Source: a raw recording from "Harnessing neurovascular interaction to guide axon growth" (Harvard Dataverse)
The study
The authors grow microvessels from human brain endothelial cells (hCMEC/D3) and human brain vascular pericytes in a collagen/hyaluronan gel inside a microfluidic device, as a scaffold for spinal cord repair. One part of the work tests the vessels' barrier by perfusing fluorescent dextran through the gel, outside the vessels. No neurons or axons are described in this assay.

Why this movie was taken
It is one of several stage positions in device 5, inferred to be a May 2017 pilot, at about day 6; culture condition is unknown and no thrombin is mentioned for this file. Positions were imaged to compare dye inside and outside lumens; a field need not contain one. Grey is 488 nm fluorescence, showing both GFP pericytes (bright cells) and 4-kDa FITC-dextran (diffuse); endothelial cells are unlabelled, and dye-excluding cells or lumens look dark. Single confocal plane, 1.24 µm/pixel, 76 frames about 40 s apart with pauses, 0 to 54.0 min, starting about 79 min into the session. Pump 3 µL/min by file name; perfusion onset unrecorded. Fixed contrast, gamma 0.7; parts of the field can saturate. Not registered: drift can move cells or focus. Abrupt view changes at frames 67, 68, 71 and 72, and occasional seams, are artefacts.

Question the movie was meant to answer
How does dextran fluorescence change over time in the gel and in any dark regions?

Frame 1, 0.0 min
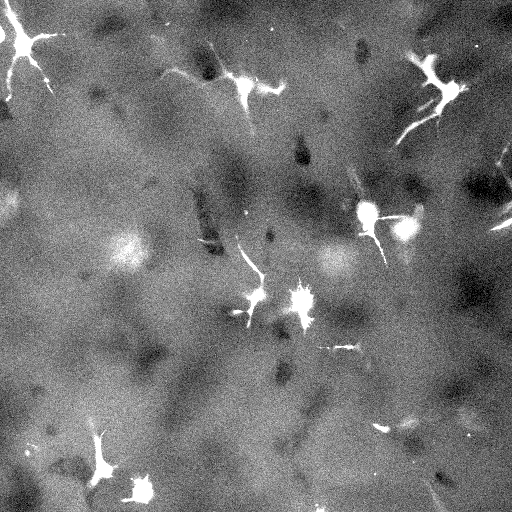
This gel is a young brain-like microvascular bed: brain endothelial cells assemble into tubes within collagen and hyaluronan, while pericytes spread through the matrix and can settle against vessel walls, where in brain they help stabilise the endothelium and its tight junctions. The experiment probes that barrier from the outside in. A 4-kDa dextran is small enough to move readily between the gel fibres but does not readily cross cell membranes, so it should fill the matrix and enter a closed lumen mainly through leaky junctions, or more slowly by vesicle transport.

The dextran already pervades the matrix, as expected about 79 minutes into the session, but its haze is weaker toward the upper right, so the gel may not have equilibrated there; uneven illumination or cell density could also contribute. GFP pericytes are mostly spread and branched, gripping the matrix with long processes, while a few are compact and spiky, perhaps less spread or retracting. Small, sharp dark bodies are probably unlabelled cells excluding dye, and the broader blurred shadows probably cells or vessels outside the focal plane. One elongated dark profile, crossed by a thin pericyte process, could be an endothelial cord or short tube, but no walled, continuous lumen is evident. Darkness alone therefore cannot yet demonstrate a barrier.

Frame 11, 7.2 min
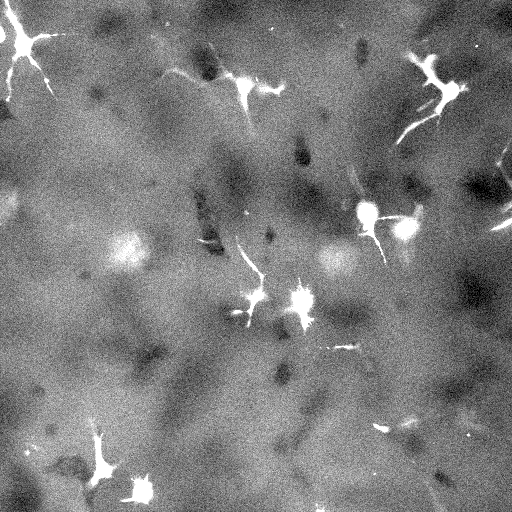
The gel is probably still taking up dextran. The interstitial haze has risen slightly, most clearly on the right side, where it started weaker, so the earlier side-to-side difference is beginning to shrink. That supports incomplete equilibration over fixed uneven illumination, although a small focus drift could contribute. A 4-kDa dextran should need minutes to tens of minutes to diffuse a few hundred micrometres through such a gel, so a slow, modest rise is plausible; flow through the matrix may add to it.

The sharp dark bodies and the elongated profile do not visibly fill as the surrounding matrix brightens. Dye is therefore not entering them quickly, but intact unlabelled cells would exclude it just as a sealed lumen would, so this still says little about junctions.

The pericytes hold their positions and branching, and the spiky ones neither spread nor round up further. Slight changes in their faint process tips are more likely focus than remodelling.

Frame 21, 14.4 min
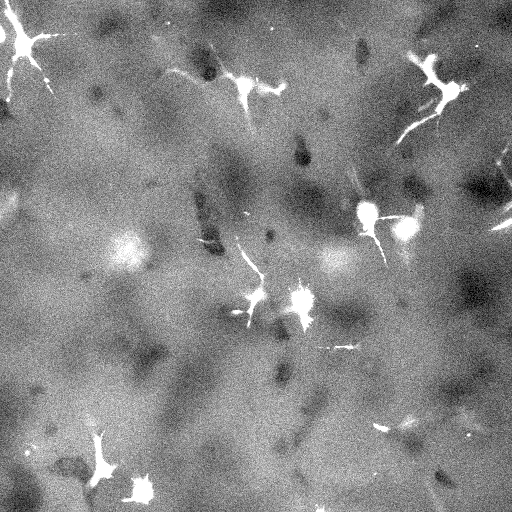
The matrix is still loading dextran, slowly but without a break. The interstitial haze rises by roughly a tenth over these seven minutes, at the same pace as before and far above the frame-to-frame flicker. It gains about 9% on the left and about 15% on the right, where it started weaker, and no sharp front crosses the field. That fits a small solute spreading through an already permeated gel while supply continues, so the side-to-side difference is being smoothed out.

The dye-excluding bodies keep the same contrast against the brightening gel. The elongated profile looks like a row of two or three dark lobes, and its darkness relative to its surroundings does not change. The lobed outline fits unlabelled cells lined up in a cord, perhaps endothelial, at least as well as an open tube. Its interior does not fill ahead of the background haze, but cell bodies would exclude dextran too, so this is not yet evidence of tight junctions.

The pericytes keep their shapes and anchorage. The lower-left cell's faint upper tip stays in place against a brighter gel, so there is no sign of retraction.

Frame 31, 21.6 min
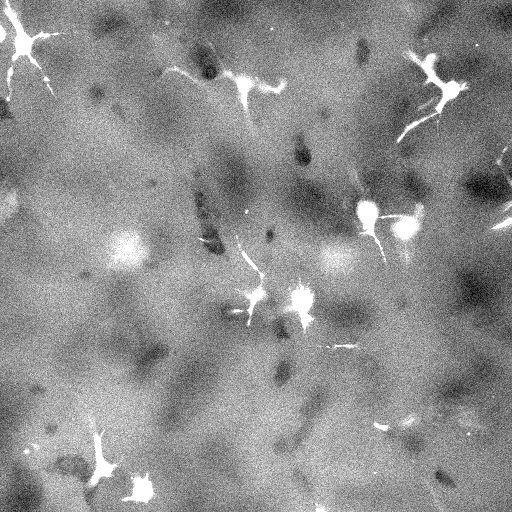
Dextran loading continues at almost the same steady pace. The interstitial haze gains roughly another tenth between 14.4 and 21.6 min, again a little faster in proportion on the right, although that side remains dimmer. Supply therefore still exceeds local spread, and the gel is not yet near a balance. Some of the remaining unevenness may come from out-of-focus cells that displace dye or from illumination, so the gradient need not be diffusive alone.

The dye-excluding bodies stay dark relative to the gel. The elongated profile looks more segmented, with lighter gaps between its lobes, which favours a chain of unlabelled cells over one continuous lumen, though a single plane could cut a tube unevenly. Another long, curved shadow in the lower centre is a little clearer and may be a second cord, again without a resolved wall.

The pericytes stay anchored. The lower-left cell keeps its faint upper process, now with less contrast against the brighter gel, and shows no retraction.

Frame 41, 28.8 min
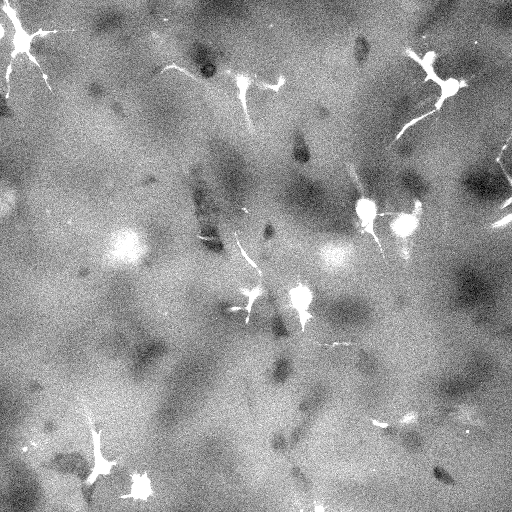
The matrix goes on taking up dextran without reaching a plateau. Apart from a brief dip at about 22 min, when the field shifts by a few micrometres, the interstitial haze keeps rising and ends roughly 8% brighter than at 21.6 min. The right side gains a little more in proportion, so the gel is still slowly evening out. Supply still outruns local spread.

The elongated profile keeps the same darkness relative to its surroundings while more of its upper end comes into view. The upper-centre pericyte's arm fades, its curved neighbouring process sharpens, and the thin bridge between the rounded cells weakens, so the focal plane is probably creeping through the gel. A compact dark body near the upper-right pericyte gains paler patches over the same minutes; the creep could produce this, so no dextran entry can be claimed.

This slightly different plane shows the curved shadow in the lower centre as several rounded, dye-excluding lobes in a row. That strengthens the case for a chain of unlabelled cells, perhaps an immature endothelial cord, over an open tube. The pericytes keep their anchorage, with no clear extension or retraction.

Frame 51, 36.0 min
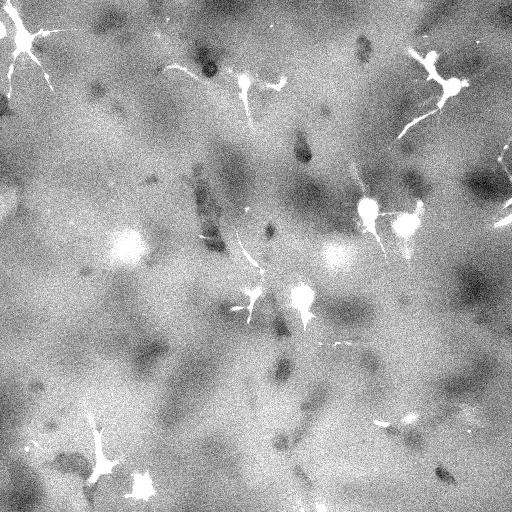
The matrix is taking up dextran faster than before. The interstitial haze gains roughly 12 to 18% between 28.8 and 36.0 min, about half as fast again as in the earlier intervals, and the whole field takes part. The right side gains most in proportion, so although it remains dimmer, the gel is evening out. Supply is outpacing loss by spread, perhaps because delivery or flow through the gel is increasing a little.

The elongated profile keeps its dark lobes and its contrast while its surroundings brighten. Its interior lightens only about in step with the gel, as expected if out-of-focus dye lies above and below intact cells. With no resolved wall or lumen, the lobes do not report junction tightness. The compact body near the upper-right pericyte continues to develop a paler side, probably as the focal plane creeps, though dye entering a damaged cell or small lumen is possible.

The pericytes keep their branches and anchorage. The thin bridge between the two rounded neighbours persists, and the cells shift by barely a micrometre together, so there is no migration.

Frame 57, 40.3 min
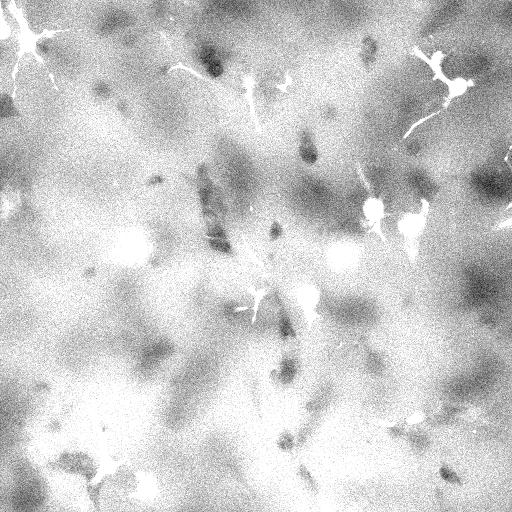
A stronger wave of dextran is now reaching this gel. The interstitial haze starts climbing steeply at about 38 min and gains about as much in these four minutes as over the preceding half hour. The rise is greatest in the lower gel, where parts begin to saturate, and weakest toward the upper right, though every region gains roughly 25 to 35% between 38 and 40 min. Three other positions in this device brighten within about two minutes of the same time. At one of them, unsaturated out-of-focus GFP pericytes keep their brightness, which argues against a lamp or detector change. Increased supply or flow through the whole gel is the best explanation. The rise follows a pause in imaging and starts as the whole device begins to shift sideways, so a disturbance of the tubing or pump is possible.

The elongated profile and the lobed chain stay darker than the gel. Their lightening could come from out-of-focus dye, so no entry is shown, and intact cells would exclude dextran anyway.

The pericytes keep their positions relative to one another. The lower-left cell's upper process and the thin bridge between the rounded neighbours fade as the haze brightens, probably from lost contrast and focus rather than retraction.

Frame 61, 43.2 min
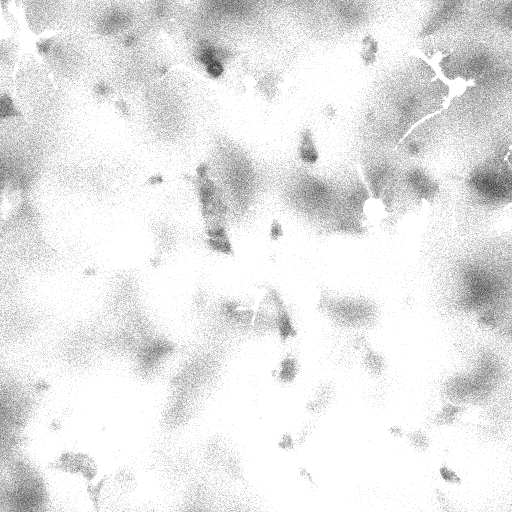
The wave of dextran is still loading the matrix, with the interstitial haze rising at every step. Much of the central and lower gel now saturates, so its true concentration can no longer be read. Where it can be read, the rise has moved to the right: the right side and upper right gain nearly 40% in these three minutes, the left side only about 20%. The earlier gain was strongest low in the gel and weakest at the upper right, so the later-filling side is now catching up. That fits dye reaching this plane first in the lower gel and then spreading rightward, although its route from outside the plane is unknown.

The elongated profile and other sharp bodies remain darker than the gel, while blurred shadows pale and shrink at their edges. Out-of-focus dextran and clipping would produce this, so leakage cannot be judged. The compact body near the upper-right pericyte is now clearly patchy, with a pale interior, extending a change that began before the wave.

The lower-left pericyte and one rounded cell merge into gel as bright as their GFP, which is not evidence of loss. The upper-right cell's lower process looks longer, but its tip was already faintly present, so focus is more likely than growth.

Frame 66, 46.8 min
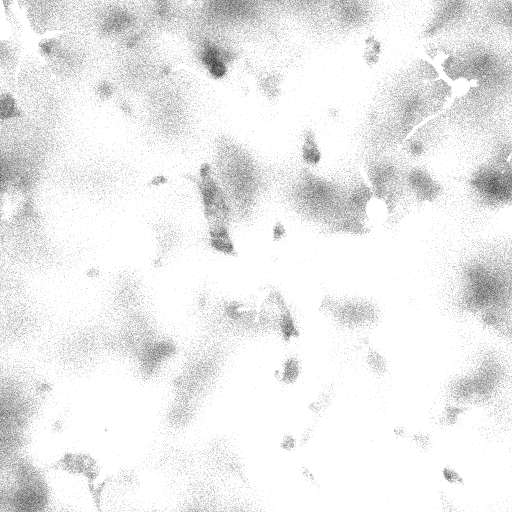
Dextran delivery to this part of the gel is slowing, but it has not stopped. The upper right still gains about 15% over these three and a half minutes, less than half its preceding rate, while the left edge gains only 1 to 3%. The upper right has therefore nearly caught up with the left margin, and the old side-to-side difference is closing as dye spreads. The central and lower gel is clipped and could still be loading unseen.

The elongated profile keeps its dark, segmented lobes even with bright dye beside it, and most small sharp bodies also stay darker than the gel. Intact cells excluding dextran explain this best. No lumen is resolved, so junction leakage remains untested.

The upper-right pericyte's lower process now looks shorter while a side branch sharpens, which supports focus over growth as the cause of its earlier lengthening. The fine processes of the small central pericyte are fading into the bright gel, probably through lost contrast rather than retraction. The cells move together with the field, so there is no sign of migration.

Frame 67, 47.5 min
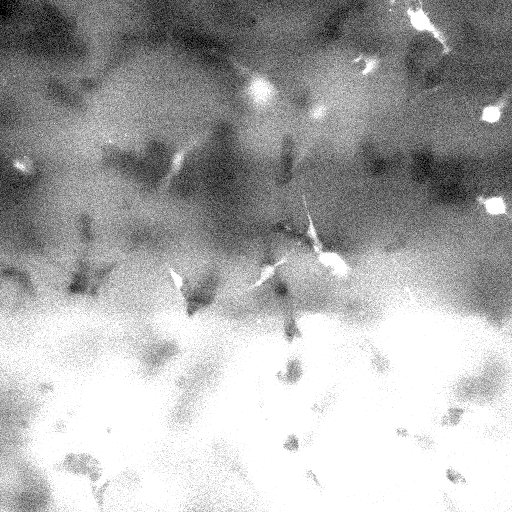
The gel has probably not lost dextran. The upper half of this frame comes from a different view, probably because focus or stage was still moving during the scan. Diffusion or flow could not clear so much dye in about 40 seconds while also replacing every pericyte there with different cells. In the lower gel, which still matches the earlier view, the matrix remains saturated and the same small bodies keep excluding dye, so no change in delivery or leakage is detectable.

The dimmer matrix in the new view may hold less dextran, or may simply return less light from another depth. The pericytes there include compact, spindle-shaped and branched cells, so the mixed morphology extends beyond the original plane. One pericyte sits against a thin, curved dye-excluding band, perhaps an endothelial cord, though motion may distort its outline and no lumen is resolved. The original elongated profile has left the view, so its exclusion of dextran cannot be followed here.

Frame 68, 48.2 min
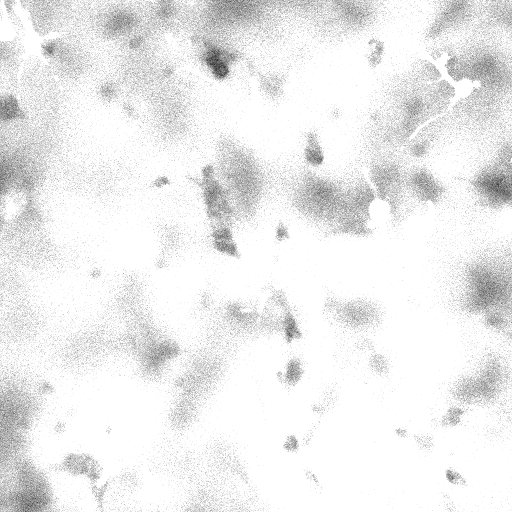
The gel has kept its dextran. The original cells are back in view and the matrix around them is bright to saturation, which confirms that the dimmer matrix at 47.5 min belonged to another plane or position and that no washout occurred. Dye is so abundant that most of the gel is clipped, so any further loading since 46.8 min would be hard to see.

The elongated profile still excludes dextran as two dark segments separated by a paler gap, and the compact dark bodies nearby do the same. Ten minutes into the stronger wave, this still fits intact unlabelled cells in a cord. No lumen is resolved, so their darkness does not measure junction tightness.

The upper-right pericyte again shows a long, curved lower process and several short branches, and the rounded pericyte keeps its fine upper process. Both therefore remain spread and anchored, supporting focus rather than growth or retraction as the cause of their earlier apparent changes.

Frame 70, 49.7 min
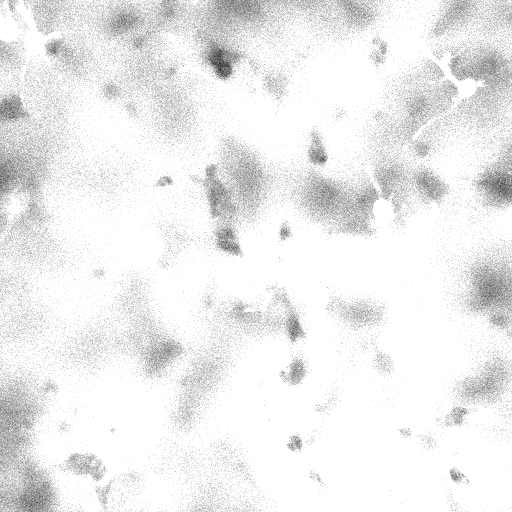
The matrix is holding its dextran load, with no sign that the stronger wave is still building or washing out. Where the haze is not clipped, at the left edge and upper right, it changes no more than it flickers between neighbouring frames. That supports supply and spread being close to balance at these margins, while further loading of the saturated central and lower gel would go unseen.

The elongated profile and most compact bodies stay darker than the gel. The gap between the profile's two segments is clearer, again favouring separate cells in a cord over a continuous tube. Beside the lobed body at the lower left, the pale rounded area that has lain between two pericytes since the start now shows mainly as a faint outline, because the surrounding gel is clipped. It is probably another unlabelled cell or cell edge partly out of focus; a small lumen cut across is possible, but no wall is resolved and no filling can be followed.

The pericytes stay anchored. The upper-right cell's lower process is fainter near the body but still reaches the same place, so it has not retracted.

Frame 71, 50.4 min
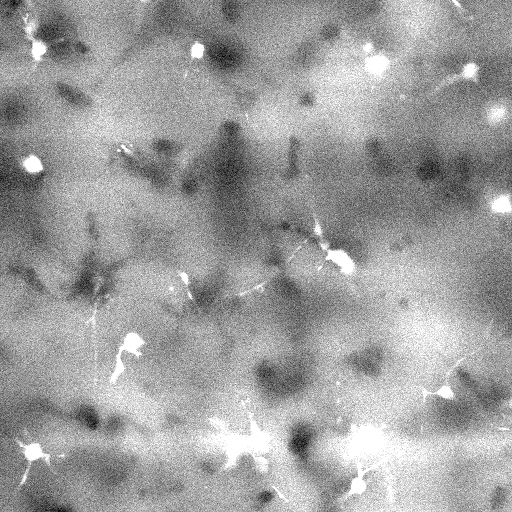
The gel has almost certainly not lost its dextran, nor have the pericytes reorganised. Every cell of the usual view has been replaced within about 40 seconds, which neither diffusion nor migration could do, so this is another plane. It is the place glimpsed in the upper gel at 47.5 min: the same pericyte lies against the same thin, curved dye-excluding band, and nearby dark bodies match. The shared sideways drift suggests a different depth at nearly the same position. The dimmer matrix may hold less dextran or return less light from that depth, so it cannot be compared with the saturated gel at 49.7 min.

This part of the gel shows how varied the pericytes are. Some are rounded with few visible processes, others are star-shaped, and one region shows thin, broken, beaded strands running past dark bodies, so a pericyte may be touching unlabelled cells there. The curved band is still darker than its surroundings about three minutes after it was first seen, as cells in a cord would be, but the focus differs slightly between the two views and no lumen is resolved. A broader curved shadow could be a bent cord or clustered cells below focus; its soft edge shows no wall, so dextran entry cannot be judged.

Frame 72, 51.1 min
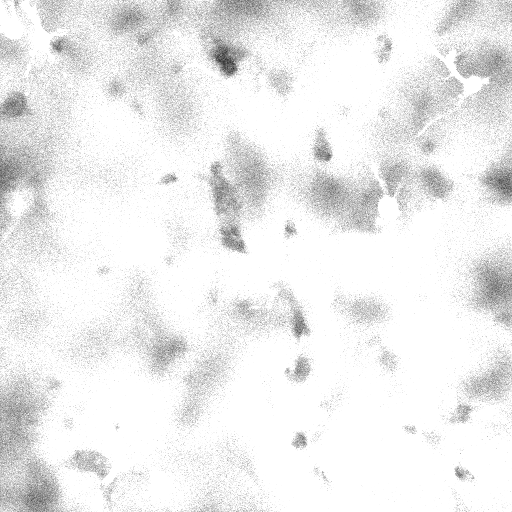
The gel still holds its high dextran load, and the dimmer matrix at 50.4 min belonged to another view. The original cells are back, surrounded by mostly saturated matrix, so there is no sign of washout or of pericytes rearranging. The left margin and parts of the upper right remain readable and dimmer, so dye is still unevenly distributed or partly hidden by out-of-focus cells. Any further loading of the clipped gel would go unseen.

The elongated profile again excludes dye as two dark segments, as do most compact bodies below it. Surviving darkness in such bright gel fits intact cell membranes, but not specifically sealed junctions. The faint rounded outline beside the lower-left lobed body persists, with a pale interior; it could be a thin cell edge or a small lumen cut across, and out-of-focus dye prevents a choice.

The upper-right pericyte keeps its long lower process and the rounded one its upper process, so both remain anchored. The broad shadow beside the rounded cell ends abruptly, probably where out-of-focus cells meet the glow of a blurred pericyte and clipped gel; no vessel wall is resolved there.

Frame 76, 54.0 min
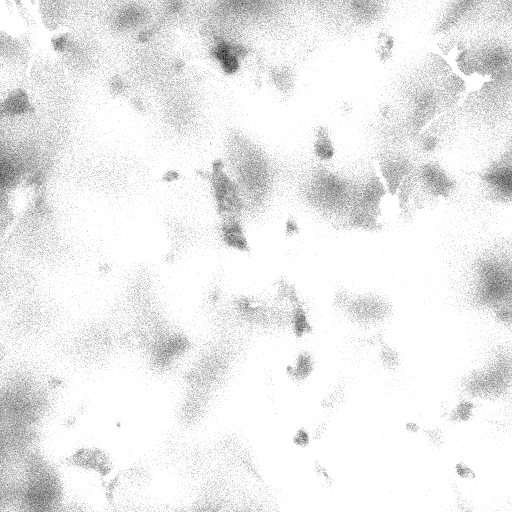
The gel ends the movie holding a high but uneven dextran load, with no detectable net uptake or washout over these three minutes. Where the haze is not clipped, at the left margin and upper right, it only flickers, so local supply and spread may be nearly balanced; the saturated gel could still be loading unseen.

The elongated profile stays dark in two segments about 16 minutes into the stronger wave, as intact, dye-excluding cells would. Published hCMEC/D3 monolayers pass 4-kDa dextran at about 7 µm per minute [PMC3623852]; with that leak, a closed lumen 20 µm wide would fill within a few minutes. If these cells are similar, lasting darkness favours solid cells over a closed lumen. The pale outline at the lower left does not measurably fill. Without a resolved lumen, this field shows matrix loading and exclusion by probable cells, not junction tightness.

The pericytes remain anchored and drift with the field. The abrupt edge beside the rounded pericyte moves with them, so it belongs to the sample; a real dye boundary remains possible, though no vessel wall is resolved.

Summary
Brain endothelial cells build vessels in collagen/hyaluronan while pericytes spread through the matrix. A 4-kDa dextran moves readily through the gel, but intact membranes exclude it, and endothelial junctions should slow its entry into closed lumens. Here the matrix already contained dextran at 0 min and loaded steadily, without a plateau, until about 36 min: the haze rose roughly 1.7-fold, faster in proportion on the initially dimmer right side. From about 38 min it climbed steeply, first most strongly in the lower gel and then on the right, and by 43.2 min much of the central and lower gel was saturated. The upper right went on rising to 46.8 min; readable margins were then nearly steady to 54.0 min. Three other positions in the device surged within about two minutes of this one. At one of them, unsaturated GFP pericytes stayed constant, so increased supply or flow through the whole gel is more likely than an illumination change. Segmented profiles and most compact bodies stayed dark relative to their surroundings, as intact unlabelled cells, perhaps in endothelial cords, would. GFP pericytes stayed anchored wherever they could be followed; slow focal creep and lost contrast best explain their apparent process changes. The field shifted by about 27 µm, mostly after 37 min and almost identically at another position, so this is device or stage drift, not migration.

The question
Partly answered. Gel fluorescence rises steadily from 0 to about 36 min, steeply between about 38 and 43.2 min, more slowly to 46.8 min, and then is roughly stable where readable through 54.0 min. Clipping hides the final level and any later loading in most of the gel. Dark regions brighten less in absolute terms and stay below the surrounding gel: the upper part of the segmented profile remains at about 0.6 of its surroundings throughout, which out-of-focus dye can explain. Blurred shadows pale for the same reason. Published hCMEC/D3 monolayers pass 4-kDa dextran at about 7 µm per minute [PMC3623852], so a closed lumen 20 µm wide with that leak would fill within minutes; lasting darkness therefore favours solid cells, unless the barrier is much tighter or clear medium flushes the lumen. No walled lumen is resolved, so the movie shows matrix loading and exclusion by probable cells, but does not measure vessel permeability. The views at 47.5 (upper part) and 50.4 min show another plane and cannot be compared with the rest.

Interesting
First, loading had two phases, with steady uptake and then a device-wide surge at about 38 min. It followed a pause in imaging and began as the device started to shift sideways, so the pump or tubing may have been disturbed, or a new flow path opened. I am confident of the rise and that it was shared, not of its trigger. Inlet pressure records, an inert fluorescent reference and tracer beads would identify it.

Second, the segmented profile and lower-central lobed chain may be endothelial cords before lumen formation, and a pericyte process crosses the first. Cell identity and contact are uncertain. Z-stacks with CD31, a lumen marker and ZO-1 would test this.

Third, a compact body near the upper-right pericyte looks evenly dark at 0 min but gains paler patches from about 24 min, before the surge, and has a pale interior by 43.2 min. It could be a cell losing membrane integrity or a small lumen admitting dextran, but the slow focal creep over the same minutes, and later clipping, could mimic both, so confidence is low. Unsaturated z-stacks with a dead-cell dye and a second, larger dextran would distinguish them.

